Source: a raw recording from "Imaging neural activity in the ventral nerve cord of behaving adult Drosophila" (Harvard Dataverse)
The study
The authors open the dorsal thorax of adult flies and remove part of the gut, so that neurons of the nerve cord and neck connective can be imaged by two-photon microscopy while the tethered fly moves its legs on an air-supported ball.

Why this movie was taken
It is one whole trial of many, collected to find out when Moonwalker Ascending Neurons are active. They project from the nerve cord to the brain; the line labels a dorsal and a ventral pair. Left: x-z cross-section of the neck connective (0.104 µm/px horizontally; vertical is depth, scale unknown). Cyan is GCaMP6s (calcium), red is tdTomato (activity-independent), white is both. Spots are not individually identified and may include other axons; the fly's left and right are unrecorded. Each frame averages 2 scans, smoothed, without added motion correction, so shifts or changes shared by both colours suggest tissue motion. Right: infrared side view, one snapshot per frame; steps and walking direction are not resolved. Yellow tint marks pixels that moved; black means no video (it covers 0.8-245.4 s). 300 frames, 0.821 s apart, 0-245.4 s. Air puffs at 115.8 and 118.1 s; otherwise behaviour is spontaneous. No control group.

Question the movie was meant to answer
Does calcium in these axons change over the trial, and is any change related to what the fly is doing?

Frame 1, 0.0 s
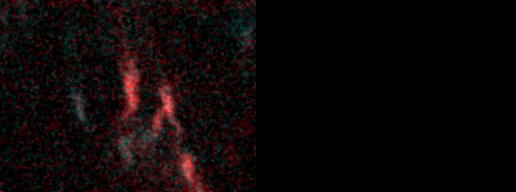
Moonwalker Ascending Neurons carry signals from the ventral nerve cord, which drives the legs, up through the neck connective to the brain. In other work, these neurons were most active while flies pushed at the ball or walked backward, and artificially activating them affected how long behaviour persists [PMC10076225], so they may report or influence locomotor state; when they fire naturally is what this trial probes. Spikes travelling along an axon open voltage-gated calcium channels, and calcium binding makes GCaMP6s brighter. That signal lasts about a second or more, so it follows bouts of firing rather than single spikes. tdTomato does not respond to calcium and marks where labelled membrane or cytoplasm lies; a real calcium rise should lift GCaMP6s relative to it.

At the start, the axons appear to be at a low calcium level. Two neighbouring profiles near the middle of the connective are dominated by tdTomato, with little GCaMP6s. The second forks and trails into a bright lower segment; this is probably one axon displaced during scanning rather than branches or a third axon. A faint lateral profile and a pale patch below the pair show the two indicators more evenly, which could mean higher resting calcium or simply different expression; one frame cannot separate these. Which profiles are dorsal Moonwalker axons is not known. The behaviour video has not begun, so whether the fly is moving or resting is unknown.

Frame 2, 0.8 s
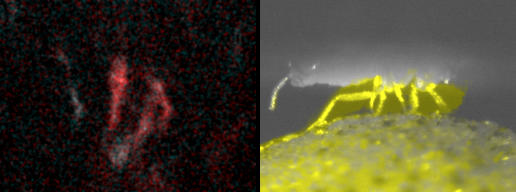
The fly's legs are working and its neck connective is being pulled about, while no axon shows a clear calcium rise yet. The central pair of profiles has shifted sideways by roughly 1 µm and changed shape, the second bending into a loop, and the lower segment that trailed from the second axon has gone. The change is obvious in tdTomato, which does not respond to calcium, so tissue motion explains it rather than any change in firing. The pale patch below the pair is somewhat clearer, but both indicators contribute, so motion explains that as well as activity does. The pair remains tdTomato-dominated, consistent with low calcium.

Behaviour becomes visible here: the fly stands with its legs on the ball, and both legs and ball are moving, with the motion tint filling the space the legs sweep through. The fly is therefore probably walking, in an unknown direction, and the forces from its legs could be what displaces the connective.

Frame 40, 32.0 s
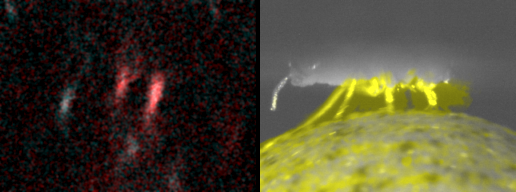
The central pair of axons went through a strong shared calcium rise and recovery. Calcium was still low at 3.3 s, began to rise at about 4.1 s, and by 5.7 s GCaMP6s outshone tdTomato in both. It peaked near 9-10 s, fell to about parity by 11.5 s, held there until 14.0 s and was close to rest again by 17-18 s. Motion distorts the profiles in places, but motion alone should not lift GCaMP6s over tdTomato, so both axons probably fired a common burst lasting several seconds, with a weaker tail. A smaller rise followed at 23-25 s, clearer in the second axon. The lateral profile showed no matching rise.

Movement alone does not predict these changes. As the main rise began the legs moved while the ball slowed, nearly stopping at 5.7 s, and at the peak both moved strongly. The final fall from 14 s came as the fly stopped; it was nearly still at 14.8-16.4 s. Yet vigorous movement at 18-22 s and again around 32.0 s, probably walking, came with low calcium. The axons may therefore signal a particular action or transition.

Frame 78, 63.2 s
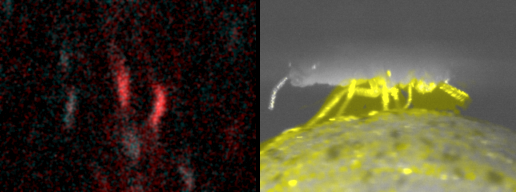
The central pair of axons went through two brief, weak calcium rises and then settled at their lowest level so far. tdTomato dominated both at 36.9 s. At 41-43 s GCaMP6s came closer to it in both profiles, most clearly in the second at 41.9 s; it was back near rest by 46.0 s, rose again at 46.8-47.6 s, and had faded by about 50 s. Both rises reached less than half the level of the burst at 9-10 s. From 55.8 to 63.2 s both axons are strongly tdTomato-dominated. Modest shared firing probably explains the two rises, though distortion at 42.7 s weakens the evidence there.

Movement again fails to predict calcium: legs and ball moved through almost the whole interval, with calcium raised or low, and the one clear pause, at 53.3-54.2 s, came with calcium low. A leg was held out off the ball at both 47.6 s (raised) and 63.2 s (low). The lateral profile keeps its fairly even balance whenever it is clear, favouring a stable expression difference or steady resting calcium.

The pair bends and breaks as the connective moves during scanning, so its changing outline reflects motion, not anatomy.

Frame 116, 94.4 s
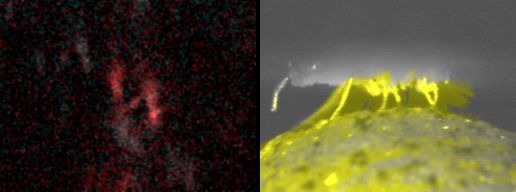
The central axons stay quiet, in the longest stretch of low calcium so far, whether the fly moves or stands. Legs and ball move through most of 63.2-94.4 s, probably sustained walking, with brief stops at about 66 and 85 s, and tdTomato dominates both profiles during movement and stops alike. The second pales slightly in places, around 83.7 and 87-90 s, but this is small and gone by 94.4 s, so it is no clear calcium event. Ongoing leg movement, and any sensory feedback it produces, is therefore not enough to drive these axons strongly, and neither is simply starting or stopping. A leg is again held out off the ball at 78.8 s without a rise, which further weakens that posture as a trigger. The earlier rises still fit some particular action or transition that did not occur here.

The lateral profile nearly disappears in both indicators at 83.7 s, then a similar one appears higher up at 89.5 and 94.4 s. Connective movement probably explains this, and it may be a different axon, so a steady balance in any single lateral axon is uncertain.

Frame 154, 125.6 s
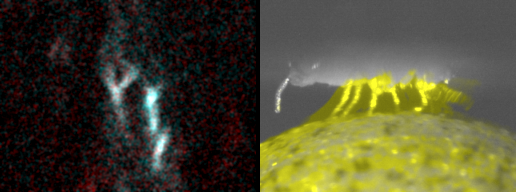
The central pair of axons went through a strong calcium rise, about as large as the burst at 9-10 s, and it followed the air puffs at 115.8 and 118.1 s. Before the puffs there was only a small, brief rise at 99-101 s. After the first puff both axons rose slightly at 116.5-117.4 s and fell back by 118.2 s. From 119.0 s calcium climbed, passing parity with tdTomato in both by 120.6 s, dipping at 122-123 s and peaking again at 124-125 s. At 125.6 s GCaMP6s still leads in both, more clearly in the second. The lateral profile shows no matching rise, so a general optical change is unlikely. Two peaks suggest firing recurred or continued for several seconds after the second puff.

The fly moves legs and ball vigorously at 120.6 and 125.6 s, but it did so at 94.4 and 110.0 s with calcium low, and was nearly still at 105-108 s, also low. Movement alone is therefore not the cause. The puff, via mechanosensory input or an action it evoked, is possible, but one puff pair cannot show this: the first burst needed no puff, and in another trial of the same fly six puffs were followed by no such rise.

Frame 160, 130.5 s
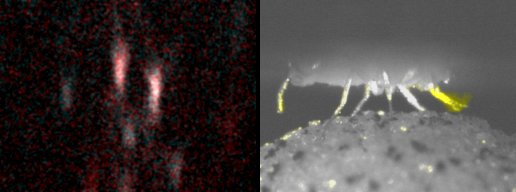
The central axons probably stopped firing strongly around 125-126 s, because their calcium fell while the fly was still moving its legs. The first axon was tdTomato-dominated again by 127.2 s and the second by 128.0 s. This lag may reflect the second axon's higher starting level. The signal halved in roughly two seconds, which is compatible with calcium being cleared and GCaMP6s relaxing after spiking drops; it is not much slower than the final fall after the first burst, from 14 s.

Legs and ball kept moving through 129.7 s, and only at 130.5 s were both nearly still, with one leg moving off the ball. The decline therefore preceded the stop, so ongoing walking cannot by itself explain the rise after the puffs; a passing puff response or a particular action still fits.

As the fly stopped, both axons became straight, unbroken profiles, supporting leg movement as the cause of their distortion. Their cores are paler at 130.5 s than at 128.9 s: tdTomato is brighter too, but GCaMP6s gained slightly more in both, so a small renewed rise around the stop is possible.

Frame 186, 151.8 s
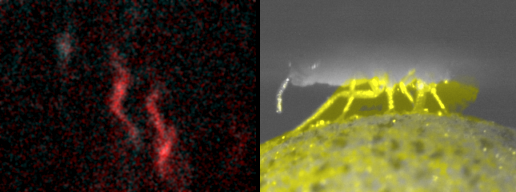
The central pair of axons returned to low calcium and mostly stayed there while the fly alternated between standing and vigorous leg movement. The slight rise at the stop had faded by 133.0 s, as the fly stood. tdTomato dominates both at 133.8 s, though distortion and dimness weaken that view, and clearly at 137.9, 141.2, 144.4 and 151.8 s. A small shared rise at 145-147 s came amid vigorous movement and had largely gone by 148.6 s. It reached well under half the level of the rise after the puffs. Legs and ball move strongly at 135-137, 141-148 and 151-152 s, probably in walking bouts, so these bouts bring no repeat of that stronger rise.

Standing brings none either: calcium is low at 138.7-140.3 s and falls to its lowest at 148.6-150.2 s, when the second axon's faint paleness is the tail of the small rise that began during movement. Neither stopping nor standing therefore seems enough to make these axons fire.

The lateral profile appears at two heights at 133.8 and 141.2 s. Displacement of one axon between averaged scans could explain this, but so could two separate axons.

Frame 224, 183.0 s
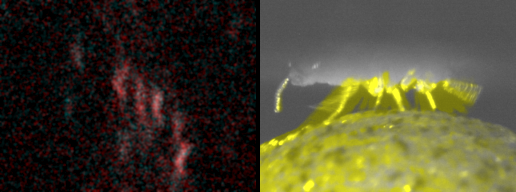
The central pair of axons went through two more strong shared calcium rises with no puff nearby, so these cells fire in separate spontaneous bursts. Only the second axon had paled at 156.8 s; both rose from 157.6 s, and by 159.2 s GCaMP6s clearly outshone tdTomato in both. The signal was falling by 162.5 s and near rest by 165.8-166.6 s. It rose again from 169.1 s, peaked at about 170-171.5 s and was low by 175.6 s. The lateral profiles did not follow, which argues against a general optical change.

Both bursts began while the legs were moving and peaked as the fly slowed. In the first, the ball and most legs came almost to rest at 159.2-160.0 s, then moved vigorously again as calcium fell. In the second, calcium had already climbed by 169.9 s, just before the fly stood from 170.7 to 178.1 s, and it decayed throughout that stand. Firing therefore probably belongs to an action during or around slowing, such as a brace or push, and not to standing. Slowing alone is not enough, since many stops brought no such rise. Movement resumed at 178.9 s with only a small rise at 180-182 s.

These rises rival the one after the puffs, so a puff is not needed.

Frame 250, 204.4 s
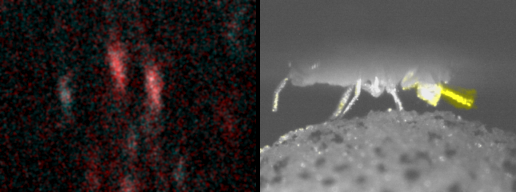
The central pair of axons fired together in another strong burst, again with no puff nearby, then returned to low calcium. tdTomato dominated both until 184.7 s, but by 186.3 s GCaMP6s matched or outshone it in both, peaking at about 187 s. The axons are similarly straight at 204.4 s yet tdTomato-dominated, so distortion cannot explain the rise, and the lateral profile did not follow. The second axon stayed above parity until 192.0 s and was faintly raised at 193.7 s, when the first was already mostly tdTomato-dominated; both were low by 196-197 s. The long shoulder suggests firing continued or recurred to about 192 s.

At 186.3-187.1 s the legs moved while the ball slowed, resembling 5.7 s, so a change in leg action or speed is possible. The fly then moved vigorously through most of the shoulder and stopped at about 194.5 s, after calcium had already fallen well below its peak. When vigorous movement restarted at 197.0 s calcium stayed low.

A small shared rise at 202-203 s came as the fly was moving, and was fading by 204.4 s, when the fly had stopped except for one leg moving off the ball. Stopping itself brought no new rise.

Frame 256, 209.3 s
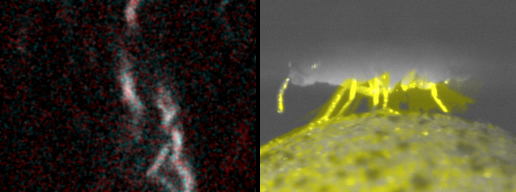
The central pair of axons fired together within about a second of the fly starting to move, a close match between a burst and the onset of an action. Both stayed tdTomato-dominated while the fly lowered its raised leg to the ball and then stood nearly still until 207.6 s. Legs, and more weakly the ball, moved at 208.5 s with calcium still low, but by 209.3 s, with vigorous movement, GCaMP6s had climbed more than threefold relative to tdTomato and came close to matching it along both. Motion distorts both views yet only the later is pale, so a calcium rise is likely; the lateral profile, however, is missing as a control.

The rise probably reflects the onset or a particular form of movement, rather than readiness to move. Starting alone is not enough, since vigorous movement restarted at 197.0 s with calcium low.

While the fly stood, a higher lateral profile replaced the lower one as the central pair shifted only slightly, favouring two separate lateral axons.

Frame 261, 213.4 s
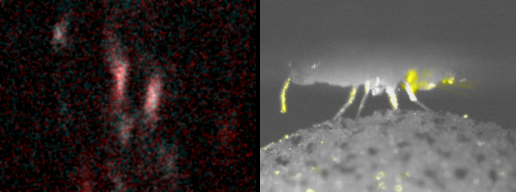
The central pair of axons finished a short shared burst that roughly matched one bout of vigorous movement. Calcium peaked at 209.3-210.1 s, when GCaMP6s was level with tdTomato in both axons and ahead of it in parts of the second. It was slipping by 210.9 s, and from 211.7 s tdTomato dominated both. The first part of the fall fits GCaMP6s clearing after firing eased, probably near 210 s. The lateral profile, missing at 209.3 s, was back at 210.1 s with its usual fairly even balance, which strengthens the case for a real calcium rise.

Legs and ball still moved strongly at 210.9 s, so calcium began falling before the bout eased. Firing may therefore mark its start or an early action within it, rather than movement throughout. The fall then paused: from 211.7 to 213.4 s calcium held at about twice its resting level while the legs moved with little ball motion and the fly came nearly to rest. Some weaker firing may have continued then, so these axons were not yet fully quiet when the fly stopped.

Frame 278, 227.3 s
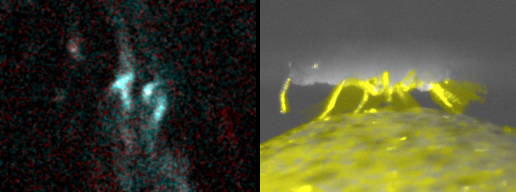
The central pair of axons fired together in one of the strongest bursts of the trial, after a full bout of movement had passed with at most slight rises. tdTomato dominated both axons while the fly stood at 215.9 s, moved from 216.7 to 224 s, with a faint paling near 220 s, and paused briefly at 224.9 s. It still did at 225.7 s, as the legs started again. By 226.5 s GCaMP6s clearly outshone it along both, and it climbed further by 227.3 s, so most of the rise came within about a second, probably from intense shared spiking.

The contrast with 222.4 s is telling: legs and ball moved vigorously and the axons were similarly bent then, yet calcium was low. Neither vigour nor distortion explains the rise, and the lateral profile did not follow. The weak signal around and below the pair also shifted toward GCaMP6s, possibly out-of-focus light from the same axons or from other active ones.

As at 209.3 s, the burst came soon after a near-still moment, but the start at 216.7 s brought none of this size. Firing therefore probably depends on which movement begins; pushing and backward walking, which these neurons signalled most strongly in other work [PMC10076225], are candidates this video cannot test.

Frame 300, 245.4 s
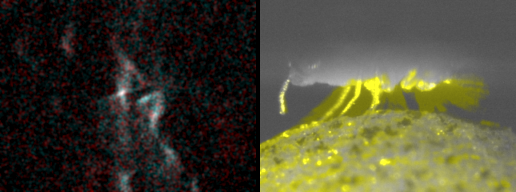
The central pair of axons kept firing for several seconds after the strong burst, recovered when the fly stopped, then rose again, more weakly, as it resumed moving. GCaMP6s stayed at or above tdTomato from 228 to 232 s, with renewed peaks near 229.8 and 231.4 s, while the fly moved in stops and starts. Calcium then fell as the fly came to rest: both axons were still pale at 233.1 s, when it was nearly still, and by 236.4 s tdTomato clearly dominated. The signal halved in little more than a second, no slower than after the puffs, so the long elevation probably reflects repeated firing rather than slow clearance.

Legs and ball moved again from 238.0 s with calcium still low, and by 239.7 s GCaMP6s was near parity in both axons. It dipped at 243-244 s and returned to about parity at 245.4 s. The lateral profile did not follow, and similar distortion at 222.4 s came with low calcium, so modest renewed firing in two waves is likely.

Over the trial, these axons' calcium changed repeatedly and together, sometimes near movement onset, but never reliably with movement itself. Which action drives them remains unresolved.

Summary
Moonwalker Ascending Neurons carry signals from the nerve cord, which drives the legs, to the brain. Firing admits calcium, which brightens GCaMP6s relative to tdTomato over seconds. The central pair of axons, possibly dorsal Moonwalker axons, sat mostly at low calcium, lowest from about 55 to 95 s, and rose together in separate bursts. Strong rises peaked near 9-10 s, at 121-125 s after the air puffs, and near 159, 170-171, 187 and 227 s; lesser ones came at 209-210 s and from 239.7 s to the end, with small ones between (23, 42, 47, 100, 146, 181, 202 s). Bursts were much commoner after about 119 s. The final falls all had half-times of roughly 1-2 s, so bursts differed mainly in how long firing lasted. Lateral profiles did not follow when visible. The fly alternated between vigorous leg movement, probably walking, and near-stillness. Movement bent and displaced the axons, but similar distortion also occurred with low calcium.

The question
Partly answered. Calcium in the central pair very probably changes: GCaMP6s rises three- to sixfold relative to tdTomato and falls back between bursts. Its relation to behaviour is suggestive only. Every clear burst began while legs were moving, and calcium never climbed appreciably during sustained standing, including the stand of 170.7-178.1 s. Several began as the ball slowed (5.7, 169.9, 186.3 s) or just after near-stillness (209.3, 226.5 s). However, vigorous movement mostly came with low calcium (63.2, 94.4, 151.8, 222.4 s), amount of movement did not correlate with calcium, and many stops and starts brought no strong rise. A rise followed the puffs, but similar ones occurred without them, and six puffs in another trial of this fly brought none. In other work these neurons signalled pushing at the ball and backward walking [PMC10076225]; with walking direction unresolved and one fly, that stays untested here.

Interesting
The two central axons rise and fall together within one sample (0.8 s), with a correlation of 0.97. The second usually shows slightly more GCaMP6s, by a similar proportion while rising and falling, so its apparent early or late paleness (156.8, 190.4 s) may be mostly an expression offset. They may share input or be coupled. Co-activity is fairly sure; the reason is not. Paired recording and silencing one cell would test it.

Calcium fell before movement ended after the puffs (126-130 s) and at 210.9 s, yet fell as or after the fly stopped at 14.8, 170.7 and 233.1 s. The axons may report a particular action within or at the edge of a bout. I am moderately confident of the timing, not of the cause. Many bouts aligned to start and stop, with tracked legs and ball rotation, would separate these.

A thin structure hanging from one end of the body swings most around burst onsets, and its motion tracks calcium better (correlation about 0.5) than leg or ball motion does (about 0.1 or less). Bursts may accompany a whole-body or postural effort, such as a brace or push. Confidence is low: its identity is unknown, puffs also move it, and the link was weaker in another trial of this fly. Tracking abdomen and body posture would test it.

